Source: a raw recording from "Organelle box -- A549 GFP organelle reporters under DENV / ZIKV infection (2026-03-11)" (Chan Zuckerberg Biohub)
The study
Live human lung adenocarcinoma A549 cells, each well carrying one GFP-tagged organelle marker, are imaged in 3D every 6 h on a spinning-disk confocal in two uninfected wells, one Dengue-virus well and one Zika-virus well. With this marker there are 9 Dengue, 9 Zika and 17 uninfected fields.

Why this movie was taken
It is one uninfected control field (well B5), to compare with infected fields; it was not chosen for what it shows. Two grey panels show the same field. Left: GFP-tagged EDC4, a marker for P-bodies, as a maximum projection that may not span the full cell depth, reduced in size and shown with gamma 0.7; the brightest parts can saturate. Right: label-free phase, one plane. Contrast is fixed across the movies of this marker. Scale 0.353 µm per pixel. Only 4 frames, at 0, 6, 12 and 18 h after the first, so cells can move, divide or detach unseen between them. In the infected wells, filming began a few hours after virus was added. No channel reports infection. Bleaching, drift and focus are not corrected. Fields of one well may overlap and are not independent replicates.

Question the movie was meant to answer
Without virus, how is the EDC4 signal distributed within and between cells, and do it, cell shape or cell number change over 18 h?

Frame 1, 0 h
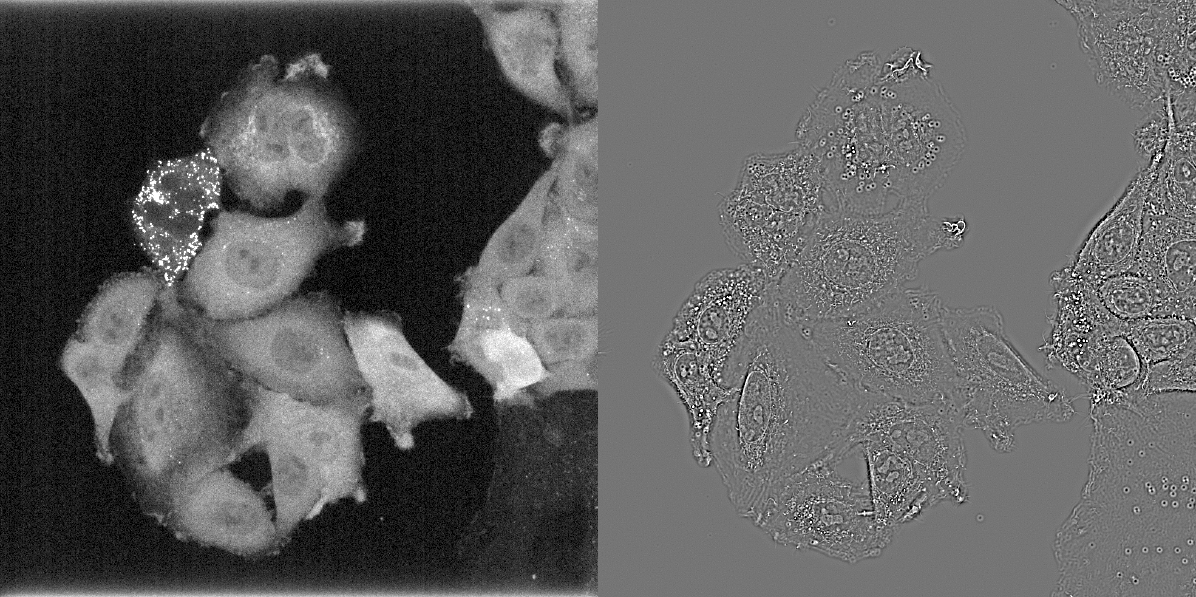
These A549 lung carcinoma cells carry GFP-tagged EDC4, a scaffold thought to recruit the decapping enzyme DCP2, its regulators and the exonuclease XRN1 for 5'-3' mRNA decay (PMC13103063). From other work, most P-body proteins exchange between these condensates and the cytosol, and P-body number varies with translation, stress and cell cycle (PMC3534667). Flaviviruses can disrupt P-bodies and inhibit XRN1 (PMC3939463), so this uninfected field shows how much the marker and the cells vary without virus.

At the start, most cells hold EDC4 mainly as a diffuse cytoplasmic pool, with weaker signal in the nucleus, weaker still in apparent nucleoli, and few small puncta, probably P-bodies; one cell at the edge of the right-hand group has a cluster of about eight. A granule-filled patch on the edge of the central island is very different: roughly 140 bright granules crowd a comparatively dim cytoplasm around at least two dark nuclear areas, so it is a binucleate cell or two cells. Typical P-body counts are about 4-7 per cell (PMC3534667), so stress, aggregated tagged protein or autofluorescent vesicles are serious alternatives to ordinary P-bodies. Total signal also differs, from two bright cells facing each other across the gap to a broad, nearly dark one beside the right-hand group, probably reflecting unequal expression and thickness.

The cells form spread, adherent islands with ruffled free edges and open space to move into. The uppermost body holds two nuclei and many vesicles, so uninfected cells already vary in shape.

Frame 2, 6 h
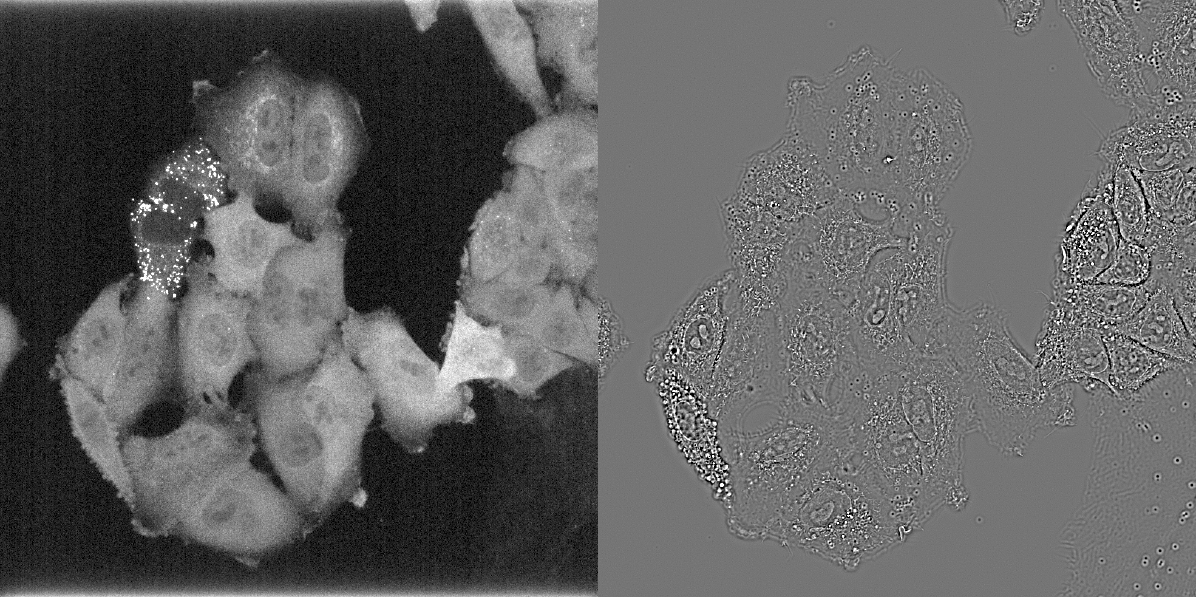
Over these 6 h the uninfected cells keep migrating and have probably divided, while EDC4 keeps much the same distribution. The bright cell at the edge of the right-hand group has spread into a pointed shape and now touches the island's own bright cell, bridging what was open space, with a dimmer neighbour close behind it. That island cell has broadened and looks dimmer, probably because the same marker pool is spread through a flatter cell, though bleaching or lower expression could contribute.

Inside the island, neighbours have shifted, small gaps have opened, and the nuclei I can count rise from 13 to 16. The island stood apart from the right-hand group at 0 h and meets it only through the two bright cells now, so division is a better explanation than immigration, although no mitosis was caught, a nucleus could have been hidden at 0 h, and a cell with two adjacent nuclei may have failed cytokinesis.

The granular patch still has dense bright granules around two dark nuclear areas, the upper one partly covered. The state is present at both times, which argues against a brief stress response, although individual granules cannot be followed. Other cells still show mostly diffuse EDC4 with a few puncta. The uppermost nuclei now lie side by side with a thin, broken dark seam between them, suggesting two tightly apposed cells, although a fold in one binucleate cell remains possible.

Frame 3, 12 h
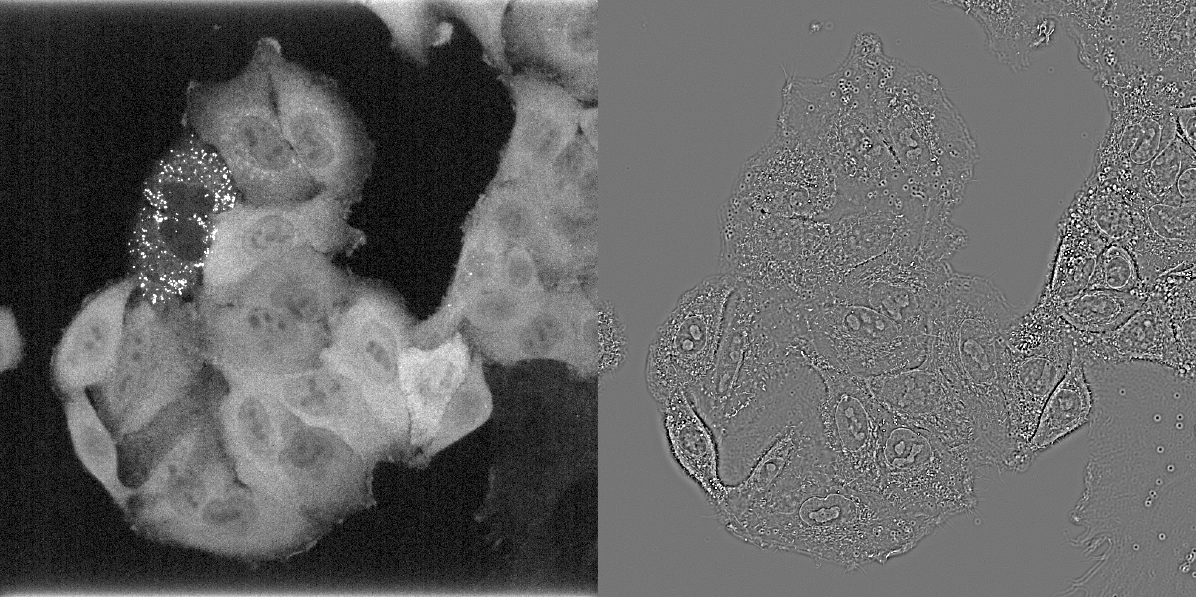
The two groups of uninfected cells are joining more firmly as neighbours spread and pack together, while EDC4 stays mostly diffuse. The brightest cell, which at 6 h only touched the island with a pointed edge, now lies along a long border with it. A dimmer cell sits on its outer side, most simply the neighbour that lay behind it at 6 h and has moved out of the right-hand group with it. Several gaps inside the island have closed, probably by cells extending thin lamellae, though one persists on its left side. The island's own nuclei still number about 16, so this interval shows joining and spreading rather than further growth in number.

The bright cell keeps its high signal beside dimmer neighbours, so expression level looks like a lasting cell property. The granular patch remains the exception: its granules are now spread more widely around two dark nuclear areas, with little cytosolic signal, and no neighbour has acquired this pattern. In phase a dark line runs between its nuclei and out to the patch's inner edge, so it may be two adjoining cells.

The seam between the uppermost nuclei has opened at its free end into a dark cleft, so two tightly apposed cells, perhaps sisters, are now more likely than one binucleate cell.

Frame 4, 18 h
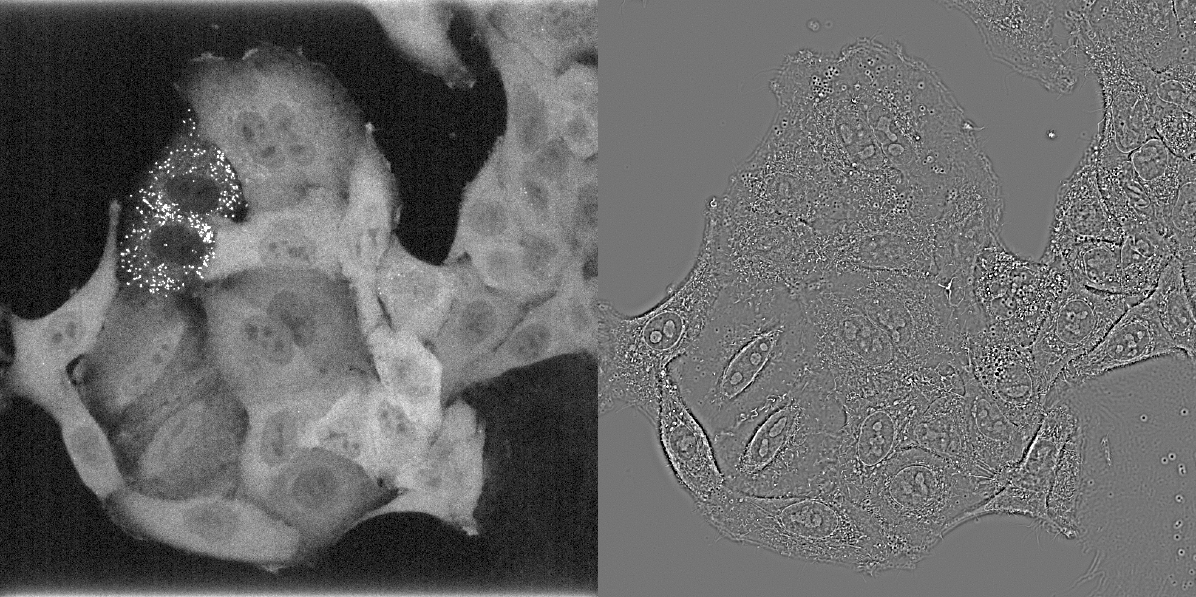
The uninfected cells complete the merger of the two groups: several now lie side by side across the former gap, and the bright cell is wedged among them as a narrow, angular body. Cells on the outer left and lower edges have drawn into long, curved bodies, probably under tension between their contacts, while two thin, dim cells with parallel long nuclei fill most of the left-hand gap. Cells with measurable marker now cover about 65% of the field, up from about 55% at 12 h. More cells appear packed at the junction, but here migration and unseen division cannot be separated.

EDC4 remains mostly diffuse. One junction cell has a few puncta beside its nucleus, probably P-bodies, but conspicuous puncta are sparse elsewhere. The granular patch still has two dark nuclei, now well spread and each ringed by granules, as expected if it has flattened. It may be a binucleate cell or two adjoining cells; either way, the pattern has lasted 18 h without virus and has not appeared elsewhere.

The uppermost nuclei now touch with no dark cleft in the EDC4 signal. Two overlapping cells would look the same in projection, so this does not erase the seam seen at 6 and 12 h, and one cell or two stays undecided.

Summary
EDC4 is a decapping scaffold and P-body component (PMC13103063). In these uninfected A549 cells it stays mostly diffuse in the cytoplasm, weaker in nuclei and nucleoli, with few puncta, from 0 to 18 h. Signal differs greatly between neighbours, probably through expression and thickness.

One granular patch is the exception: from 0 h about 140 bright granules crowd a dim cytoplasm around two dark nuclear areas. It persists in all four frames as the patch flattens, and no other visible cell acquires it.

Meanwhile the cells spread, migrate and build contacts. Two groups separated at 0 h touch through a bright cell at 6 h, share a long border at 12 h and are joined by several cells at 18 h. Cells with measurable marker cover about 45% of the field at 0 h and 65% at 18 h. Gaps opened inside the island at 6 h and largely filled by 18 h, while outer cells became elongated. Countable nuclei in the then nearly isolated island rise from 13 to 16 in the first 6 h, probably through unseen division.

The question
The movie answers this partly. All four frames show a mostly diffuse distribution within cells, strong differences in total signal between cells, and one lasting granular outlier. No field-wide move toward puncta occurs. Outside the granular patch, the most conspicuous spots fall from 11 at 0 h to 3-5 later, though the cell area grows; the numbers are small and noise adds false spots. Three other uninfected fields show no consistent fall, so this is not a reliable trend. Diffuse signal falls by about 7%, from bleaching, flattening or lower expression. Cell shape clearly changes through spreading, elongation and merging. Nuclear number in the island rises early, then stays near 16 until the groups merge; no mitosis was caught and cells cross the field edges, so a growth rate is unmeasured. One field cannot give the frequency of granular cells or show any effect of virus.

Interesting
First, the granular patch has two nuclear areas throughout, with a dark line between them in phase at 12 h, so it is two adjoining cells or one binucleate cell; division during the movie is not needed. With roughly 70 granules per nucleus it far exceeds the 4-7 P-bodies usual in another human line, where number is not remembered through mitosis (PMC3534667). Aggregated tag, lysosomes or autofluorescence may therefore be likelier than ordinary P-bodies; confidence is low. Staining for DCP1A, G3BP1 and LAMP1, an unlabelled emission channel and a membrane marker would decide.

Second, a very broad cell beside the right-hand group stays nearly dark throughout, though slightly above the empty background. It may have lost or silenced the tag, or be thin and senescent. I am confident that it is dim, not why. EDC4 antibody, GFP sequence detection and β-galactosidase staining would test this.

Third, the uppermost pair of nuclei shows no dark seam at 0 h, a seam at 6 h, an open cleft at 12 h and none at 18 h. Two cells sliding over each other would explain this better than one binucleate cell, with moderate confidence. Their perinuclear EDC4 speckle is strong at 0 and 6 h and much smoother by 18 h, while the vesicles in phase remain about as numerous but more scattered. P-body dispersal or flattening could explain the smoothing; confidence is low. Full-depth, frequent imaging with membrane and second P-body markers would distinguish them.

